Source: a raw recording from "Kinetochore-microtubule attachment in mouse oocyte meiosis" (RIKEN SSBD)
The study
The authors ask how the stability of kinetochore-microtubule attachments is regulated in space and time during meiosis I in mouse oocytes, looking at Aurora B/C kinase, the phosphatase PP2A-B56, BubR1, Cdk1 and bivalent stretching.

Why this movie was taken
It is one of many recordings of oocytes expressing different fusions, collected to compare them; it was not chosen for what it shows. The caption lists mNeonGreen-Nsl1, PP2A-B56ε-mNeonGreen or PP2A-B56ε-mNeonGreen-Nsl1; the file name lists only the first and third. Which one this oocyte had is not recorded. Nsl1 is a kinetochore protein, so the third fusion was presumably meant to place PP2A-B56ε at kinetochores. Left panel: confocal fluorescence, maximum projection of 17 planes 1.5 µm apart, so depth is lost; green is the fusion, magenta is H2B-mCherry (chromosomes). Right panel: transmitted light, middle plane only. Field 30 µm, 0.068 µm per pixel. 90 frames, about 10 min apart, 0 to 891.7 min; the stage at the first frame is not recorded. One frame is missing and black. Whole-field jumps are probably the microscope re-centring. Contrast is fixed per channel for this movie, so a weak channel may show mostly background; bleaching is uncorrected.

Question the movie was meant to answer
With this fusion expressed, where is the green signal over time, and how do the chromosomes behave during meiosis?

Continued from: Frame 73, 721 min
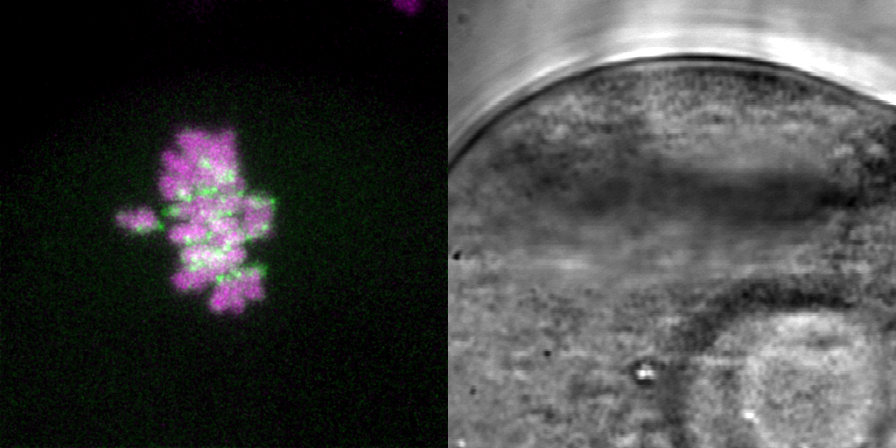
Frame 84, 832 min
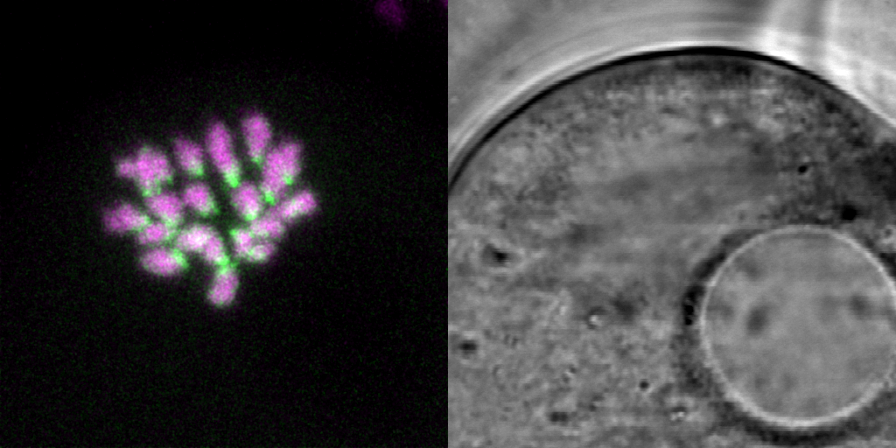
The oocyte stays in meiosis II without anaphase, but its two-sided chromosome plate gives way to a radial rosette. At 741 to 761 min chromosomes still lie across the spindle, with more straying to the side opposite the small outlier. From 781 min they spread apart, and by 832 min they cover about 14 µm, most with fusion-marked kinetochores inward and arms outward.

Two explanations fit. The spindle may have turned end-on: sister kinetochores would then overlap in depth, and a plate already about 12 µm long would look this wide. Alternatively, the spindle may have shortened or lost bipolarity, returning chromosomes to a prometaphase-like arrangement. The elongated granule-free zone becoming indistinct fits either. Roughly 20 bodies remain, which argues against wholesale sister separation.

The outlier moves to the group's edge by 792 min and can no longer be identified with confidence. The large round body beside the spindle, a vacuole or perhaps an oil droplet from injection, comes into focus. It is about 13.5 µm wide, as at 271 min, so it is not swelling. Other oocytes of this set carry similar bodies and still divide, which makes it a poor sign of stress. The fusion stays on kinetochores and along the arms, with the dots standing out slightly less.

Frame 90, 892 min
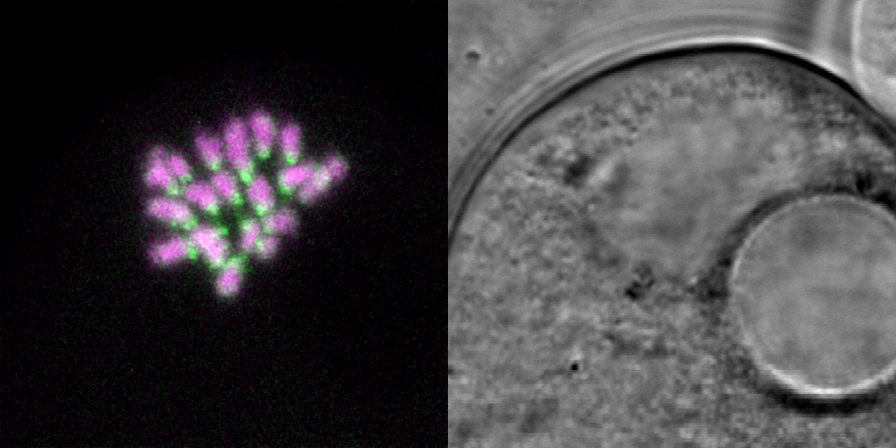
The oocyte ends the recording still in meiosis II, without anaphase, its chromosomes settled into a nearly stationary rosette. Most keep the same neighbours and the group stays about 13 to 14 µm across, so attachments are rearranging less than earlier, when chromosomes repeatedly left and rejoined the plate. Small shifts continue: two chromosomes on one edge come to lie side by side, pointing outward.

Most chromosomes hold their fusion-marked kinetochores toward a shared region below the group's middle, with arms outward, and no two-sided plate returns. The granule-free zone, once elongated, becomes compact and rounded, matching the chromosome area. A collapsed or monopolar spindle would explain this, but so would a bipolar spindle viewed obliquely end-on; without microtubules or depth, neither is excluded.

The large round body keeps its width but sits closer to the spindle zone, possibly crowding it. The fusion remains on kinetochores, consistent with continued arrest, and along the chromosome arms at an unchanged level, while its identity remains unresolved.

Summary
Meiotic chromosomes move because kinetochores bind spindle microtubules; Aurora B/C loosens these attachments and PP2A-B56 stabilises them. This oocyte began in prophase, with chromatin around its nucleolus. By 20 to 30 min the nucleolus had dissolved and the envelope probably broken down, and by 90 min the bivalents were separating. They formed a ring by 130 min, probably around a microtubule ball. From 180 to 210 min they turned along a common axis, which suggests a bipolar spindle and spreading biorientation, but formed no tight plate. Homologues had separated by 291 min, and the midzone narrowed by 311 min as a polar body probably formed. Retained chromosomes stayed packed until about 351 min, then spread for meiosis II. A plate formed by 511 min, but chromosomes repeatedly left and rejoined it. From 781 min it became a rosette, which was nearly stationary at 892 min. There was no anaphase II, as expected of arrested eggs.

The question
The movie answers partly. It clearly locates the fusion: in a few probable centromere spots at 0 min, across the nuclear area and chromatin at 20 min, then as sharp kinetochore dots that brighten until 281 min. It fills the midzone and probable midbody at 291 to 311 min, fades from kinetochores, and returns there from 371 min until 892 min. In meiosis II it also spreads along the chromosome arms, rising from about 431 to 661 min and then levelling off, while polar-body chromatin stays nearly free of it. Chromosome behaviour is also clear: biorientation spreading from 180 to 210 min, homologue separation by 291 min without a tight plate, then unstable meiosis II alignment (431, 581 and 892 min). Because the fusion's identity is unrecorded, there is no identified control and microtubules are unlabelled, it cannot show whether PP2A-B56 caused any of this.

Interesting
1. Anaphase I came about 4.4 h after envelope breakdown, without a tight plate, when other work still finds metaphase I at 6 h [PMC7253481]. Three other oocytes of this set divide at about 4.7 to 5.8 h, so shared conditions may explain much of it. The timing is fairly certain, the cause is not. Compare identified fusions, phosphatase-dead versions and uninjected oocytes, imaging Mad2 and cold-stable microtubules.

2. The fusion does not stay confined to kinetochores: it gathers at the midzone in anaphase I and coats chromosome arms in meiosis II. Both localisations are certain, their function is a guess. Three other oocytes show the midzone signal, so it does not identify the fusion. It could mean PP2A-B56 acts at these sites, or that surplus fusion binds there. Compare all three fusions at several doses, then stain endogenous B56 and test a binding-deficient B56.

3. The meiosis II plate becomes a rosette beside a large round body. That body is no late stress product: a similar one lies near the nucleus at 0 min, it is about 13.5 µm wide at both 271 and 892 min, and other oocytes of the set carry such bodies. The spindle may have collapsed or turned end-on; neither is certain. Label tubulin and poles, inspect the original z-stacks, and compare oocytes at lower light exposure.

